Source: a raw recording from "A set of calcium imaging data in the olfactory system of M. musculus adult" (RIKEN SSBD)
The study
In vivo two-photon GCaMP imaging of the adult mouse olfactory system (sensory neuron cell bodies, their axon terminals in glomeruli, mitral/tufted cells), comparing activity during nasal airflow and during odors at several dilutions.

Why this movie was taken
It is one trial of a concentration series that also has blank, butyric acid and 'Hex' trials; this one is labelled butyric acid 1:8100 (inferred from 'Bua8100'). The mouse is living and tracheotomized, with artificial sniffing, one cycle per 0.6 s (inferred). Mitral/tufted cells, probably their dendrites in glomeruli (inferred), carry GCaMP3, brighter when calcium rises. Both panels show the same 509 x 24 µm strip (0.66 µm per displayed pixel). Top: gray fluorescence, fixed contrast, lightly smoothed. Bottom: dF/F against the mean of 48-53 s, 4 µm blur: black no change, red +30%, yellow +80%, white +150% or more, blue -25%, cyan -50%. 207 frames, 0.106 s apart, each the mean of 3 scans, cover 48.0-69.8 s of a 73 s recording. Odor onset is not recorded; about 55 s is inferred from other trials sampled in the series. Odor end is not given. No motion or bleaching correction; detector offset not subtracted, so dF/F size is approximate.

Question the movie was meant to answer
Does fluorescence in this strip change around the presumed odor time at this dilution, and if so where, when and in which direction?

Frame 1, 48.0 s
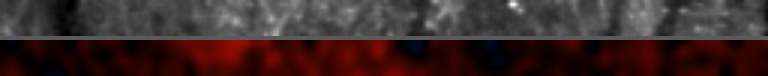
The strip crosses the surface of a living mouse's olfactory bulb, where mitral and tufted cells probably spread their dendritic tufts inside glomeruli. In the mouse, each glomerulus gathers axons from sensory neurons sharing one odorant receptor. Those axons release glutamate onto the tufts, and local interneurons can suppress both the axon terminals and the tufts. Calcium entering the excited dendrites brightens GCaMP3, while inhibition can lower it if there was ongoing activity to remove. Some sensory neurons also respond to airflow pressure, so the artificial sniffs alone may drive the network about every 0.6 s. The experiment asks whether dilute butyric acid, probably arriving near 55 s, adds to or suppresses that drive.

Now, presumably before odor, the tufts already vary in calcium: dense fine neuropil fluoresces along the strip, broken by dark gaps that are probably blood vessels or borders between glomeruli. Much of it sits slightly above its 48–53 s mean, most clearly, at about 10% on average and nearly 20% in the strongest spots, in a broad stretch left of centre, while a few small patches lie just below. This fits spontaneous or airflow-driven activity, but one frame cannot separate a sniff-locked peak from a slow decline, bleaching or tissue movement.

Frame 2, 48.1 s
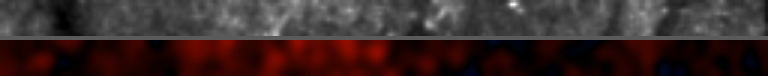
The mitral/tufted dendrites stay in much the same state over this tenth of a second, about a sixth of a sniff cycle. The neuropil left of centre still sits about 10%, and locally nearly 20%, above its 48–53 s mean. Within it, the strongest patches have only rearranged: its left part fades a little while spots nearer the centre persist or strengthen, and patches toward the other end hover around baseline.

I would not read this as activity passing from one glomerulus to the next. Purified GCaMP3 releases calcium with a half-time of about 0.13 s at body temperature [PMC4630588], so a single patch could dim partly in this time, but changes this small and scattered are more likely photon noise. The part that carries over, a broad elevation across neighbouring neuropil, is more compatible with slowly decaying calcium or a drifting baseline. Whether it follows the sniffs needs at least a full cycle to judge.

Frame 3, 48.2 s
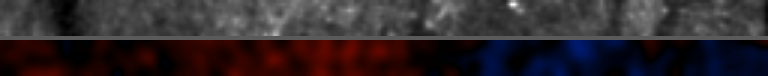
The dendrites in the right-hand two-fifths of the strip begin to lose fluorescence together. Neuropil that hovered just above its 48–53 s mean now lies a few percent below it in broad, merging patches, while the tufts left of centre stay elevated by about 5–10%. Because the dimming spans so much neuropil, photon noise in isolated patches is a less likely explanation here.

One possibility is that airflow-driven calcium is being cleared between sniffs, perhaps helped by local inhibition. A fall of about 5% within 0.1 s is within GCaMP3's reach, since its calcium release has a half-time near 0.13 s at body temperature [PMC4630588]. A slight shift or tilt of the tissue out of focus could also dim one side, though the fine texture stays recognisable and in place. Whether the fall returns at each sniff, and whether it respects tissue borders, should help separate these. At 48.2 s this still belongs to the presumed pre-odor baseline.

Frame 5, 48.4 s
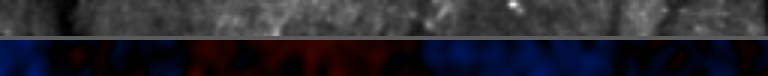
The dendrites left of centre are losing their calcium elevation. Over about 0.2 s their excess over the 48–53 s mean shrinks from about 10% to 3%, and the tufts at the far left dip about 5% below it. A graded fall like this suits what GCaMP3 can report as calcium is pumped out of dendrites after an excitatory bout, perhaps the tail of an airflow-driven response, though baseline drift could also contribute.

The whole right-hand part of the strip reaches its low point together at 48.3 s, about 5–7% below its mean. A tenth of a second later the low signal fills only the neuropil between two dark gaps, about 130 µm apart, while the neuropil beyond the second gap has nearly returned to baseline. That stretch is near the size of one large glomerulus, so tufts sharing the same input may be recovering together, slightly later than their neighbours. Different glomeruli may follow the sniff at slightly different phases, but one fall, before the presumed odor, cannot establish a rhythm.

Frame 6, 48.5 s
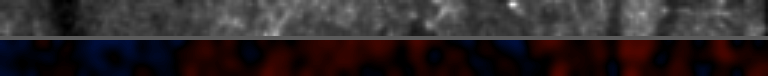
The dendrites right of centre regain their fluorescence quickly. Across the neuropil between the two dark gaps, the deficit of about 5% gives way within 0.1 s to values near or slightly above the mean, with only a few low patches left. The tufts beyond the second gap rise a few percent above it, up to about 10% in spots. Meanwhile the neuropil near the left end stays slightly low or near its mean, and the stretch left of centre keeps only a small excess.

GCaMP3 can brighten this fast if a sniff-driven burst of sensory input opens calcium channels in the dendrites, and the sniff cycle is nearly complete. The dip came and went at similar speeds, which does not exclude calcium, because small signals averaged over many tufts can rise and fall smoothly within a sniff. Some fine processes at the right look clearer now, so a small change of focus is possible, but the tissue does not shift sideways and the neuropil left of centre does not take part. Airflow-driven input is therefore the likelier reading, though one cycle cannot prove it. This remains presumed pre-odor variation.

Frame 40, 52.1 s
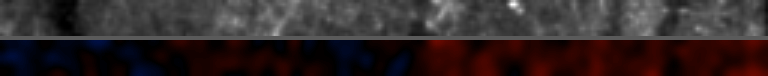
Before the presumed odor, the mitral/tufted tufts show no lasting activation, but many follow the artificial sniff. The neuropil left of centre, which began about 10% above its mean, now stays close to it through a whole cycle. This fits the end of an earlier bout of activity or a slow baseline drift.

The right half instead swings in every cycle, by about 5% either side of its mean, from about 4% above at 51.6 s to 6% below at 51.9 s and 6% above at 52.1 s. Peaks recur every 0.6 s from 48.6 s on, so airflow coupling is likely. The swing brightens the whole of this neuropil, without shifting it sideways, and all but ends at the dark border with the stretch left of centre. Movement would be expected to spill across such a border and to mix brightening with dimming, so it is the weaker explanation. The two territories at the right end peak almost together with their neighbour, while the left end follows about 0.1 s later, so sniff phase differs modestly along the strip. An odor response would need to outlast or exceed this swing.

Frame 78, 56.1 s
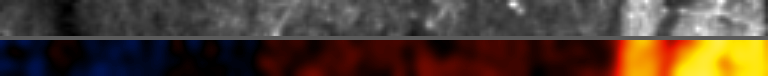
Mitral/tufted dendrites at the right end have become strongly activated, probably because butyric acid reached sensory neurons whose axons converge there. Both territories flanking the oblique dark gap sit near their mean at 54.8 s, begin to rise at 54.9 s and exceed 100% by 55.2 s, peaking at about 120–125%. That far outstrips the earlier swing of about 5%, and the same fine processes shine brighter in place, so movement is an unlikely cause. In a blank trial of the same series, these territories rise only in sniff-sized bursts, up to about 35%. A change in airflow may therefore contribute, but cannot explain most of this response.

The strong rise stops sharply at the dark border on their left, as expected if glutamate from one receptor's axons excites only its own glomerulus. Weaker activity spreads much further: at 55.3–55.4 s the neuropil across the border reaches about 25%, and the stretch left of centre and the left end reach about 15–20%. Only the dark gap near the left end and the neuropil beside it stay near baseline. By 56.1 s the left end has dropped slightly below its mean.

Meanwhile the narrow territory falls to about 60% and the broader one to about 80%. Calcium clearance between sniffs, local inhibition or adaptation could each contribute. The different decay hints at two glomeruli, though a vessel could be crossing one. The onset fits the presumed odor time.

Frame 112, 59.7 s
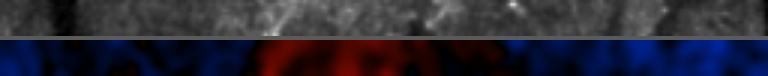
The strong odor response at the right end is over. The broader territory is back at its mean by about 57.2 s and the narrow one soon after, and both now lie roughly 5–12% below it for a whole cycle. The butyric acid had probably not stopped: in a 'Hex' trial of the same series the strongest glomerular response holds until about 61.5 s. Receptor adaptation or local inhibition more likely cut the drive while odor was still present.

The undershoot suggests that ongoing activity has been removed. Neighbouring neuropil still swings from slightly below its mean to about 10% above and back within the cycle, while the right end, which joined that swing before odor, barely rises with it. In the blank trial the same two territories burst with each sniff at this time, so this loss is specific to the butyric acid trial.

Left of centre, tufts are raised throughout the cycle, from about 7% to 17% on average, in bursts that recur at the sniff interval and end at an abrupt edge resembling a glomerular border. The same stretch, with the same edge, responds more strongly to higher concentrations of butyric acid and stays near baseline in the blank trial. This is therefore probably a weak odor response carried on the sniff rhythm, not a return of the drifting elevation seen at 48 s.

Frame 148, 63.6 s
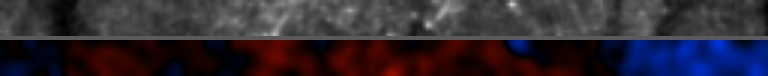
The tufts at the right end that responded to butyric acid are now held below their pre-odor level. Both territories, 5–12% below the mean at 59.7 s, lie about 10–15% below it throughout a cycle at 63 s. The deficit stops at the same dark border that contained the strong odor response, and neighbouring neuropil has not dimmed, so bleaching or a focus shift is unlikely. Odor-evoked suppression of ongoing activity is known in mitral and tufted cells [PMC6597857]. Here these dendrites have probably lost airflow-driven excitation, through adapted sensory neurons, lasting inhibition of their axon terminals, or slow hyperpolarization of the mitral/tufted cells themselves. The same dip follows higher concentrations of butyric acid, but not the blank trial.

Neuropil just across the border still swings with each sniff, from about 10% above to slightly below its mean, while the suppressed territories barely follow.

Left of centre, the sniff-locked response grew, with bursts of about 25% at 61.2 and 61.9 s, then faded below 10% by 63 s, which blurs its edge with slightly raised neuropil toward the left. A peak and decline near the time odor probably ended, as judged from the 'Hex' trial, fits a weak excitatory odor response better than aimless drift.

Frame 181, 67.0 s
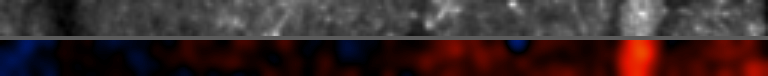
Mitral/tufted dendrites in the narrow territory at the right end have resumed bursting with the sniff, about 12 s after presumed odor onset, ahead of those across the oblique dark gap. Its suppression lifts by about 64.6–65 s, and bursts then recur every 0.6 s and grow, from about 10% at 65.1 s and 65.8 s to 20–25% at 66.4 s. The latest climbs from near its mean at 66.8 s to about 25% at 66.9 s and 30–35% at 67.0 s. The broader territory stayed about 13% low until nearly 66 s, swings around its mean only from 66.5 s and reaches just 10% now. Such different recovery favours two glomeruli over one crossed by a vessel.

The latest rise fills the narrow territory, stops at both borders and begins while neighbouring neuropil is near its mean, so movement explains it poorly. The regular spacing makes airflow-driven input more likely than spontaneous bursting, and its growth suggests a rebound as inhibition or adaptation lifts.

The return of fluorescence in both territories argues against bleaching as the cause of the earlier dip. Left of centre, the earlier elevation has largely subsided, as expected if that weak odor response has ended.

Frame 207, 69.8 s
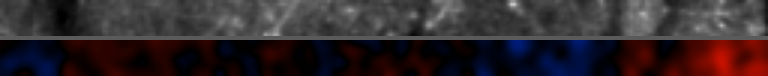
Both right-end territories now burst with every sniff, each with its own timing, which strengthens the case for two glomeruli. Since 67 s the bursts have kept their 0.6 s spacing and grown, to about 45% in the narrow territory and 40% in the broader one. In the last cycle, mitral/tufted calcium in the narrow one leaps from about 20% above the mean at 69.3 s to 45–50% by 69.4–69.5 s, then falls below 10% by 69.8 s. The broader one peaks at about 40% around 69.5–69.6 s and still holds about 15% at the end. It trails by about 0.1 s throughout this series, whereas the two peaked almost together before odor. The neuropil across the border is below its mean as the last burst begins, so movement is again unlikely.

Airflow-driven input reaching the two glomeruli at different phases is probable, as inhibition or adaptation lifts; the steady spacing makes spontaneous bursting less likely.

In this trial, the main change is therefore excitation at the right end near the presumed odor time, then a dip and a rebound. These late bursts reach over a third of the earlier response. The blank trial of the series shows sniff-sized bursts of up to about 35% around the odor time, but no surge above 100%, no dip and no late bursts, so most of the sequence here can be credited to butyric acid. Repeats at this dilution would still be needed.

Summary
Odor-activated sensory axons release glutamate onto mitral/tufted dendrites in glomeruli, where local interneurons can restrain the axons and the dendrites. GCaMP3 reports the resulting calcium. From 48 s to about 54.8 s the strip showed only modest variation: a fading elevation of about 10% left of centre and a swing of about 5% either side of the mean across the right half. That swing recurred every 0.6 s and stopped at a tissue border, so it is probably airflow-driven calcium rather than movement. Both right-end territories rose steeply from about 54.9 s, peaked at 120–125% within half a second, and returned to their mean by about 57–58 s. Weaker activity of 15–25% reached most of the strip at 55.3–55.4 s, including the left end. The right-end territories then lay below their mean, the narrow one until about 65 s and the broader one until about 66.5 s, deepest at about 15%. Left of centre, a weak sniff-locked response continued, peaked at about 25% near 61–62 s and faded. As suppression lifted, both right-end territories fired growing bursts every 0.6 s, up to 40–48%, the narrow one about 0.1 s ahead.

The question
The movie answers this clearly for when, where and in which direction. Both right-end territories, probably glomeruli, brightened from about 54.9 s, matching the inferred odor time, exceeded 100% by 55.2 s and far outstripped the pre-odor swing. Neighbouring neuropil rose only to about 25%. A decrease of 5–15% followed in the same territories (59.7 and 63.6 s). The stretch left of centre also rose weakly, in bursts of about 10–28% between 55 and 63 s.

The cause is clearer when other trials of the series are compared. In one blank trial the right-end territories burst with each sniff from about 55.2 to 61.4 s, up to about 35%, so part of any change at 55 s may come from switching the airflow or from traces of odor. The surge above 100%, the dip and the late bursts are absent from that blank and appear at 1:300 and 1:100 butyric acid. The stretch left of centre also responds at those concentrations and stays near baseline in the blank. Odor timing is not recorded and only one blank trial was compared, so repeats at this dilution are still needed.

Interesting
1. A response lasting 2–3 s was followed by suppression lasting about 7–9 s. Since a 'Hex' trial suggests that odor continued to about 61.5 s, the response probably ended and the suppression began while odor was still present. Lasting presynaptic inhibition, receptor adaptation or mitral/tufted hyperpolarization could cause it; the dip is fairly certain, its mechanism is not. Varying odor duration, imaging sensory terminals and blocking GABA-B receptors would help separate these.

2. Sniff-rate bursts returned much stronger than the pre-odor modulation. Late bursts also follow the higher butyric acid concentrations but not the blank or 'Hex' trials examined, so a rebound after suppression is more likely than a general change in airflow; residual odor could still contribute. I am confident of the rhythm and less sure of the cause. Longer recordings, pausing sniffing or changing its rate, and logging odor and airflow would test this.

3. The two right-end territories responded together but decayed, recovered and peaked at different times. In other trials they separate further: 'Hex' drives the narrow one to about 55% and the broader one only to about 20%, and at 1:100 butyric acid the broader one bursts at 60–61 s while the narrow one stays below or near its mean. They are therefore probably two glomeruli with different receptor input. Labelling glomerular borders and vessels, with sniff-phase averaging over many odors, would confirm it.

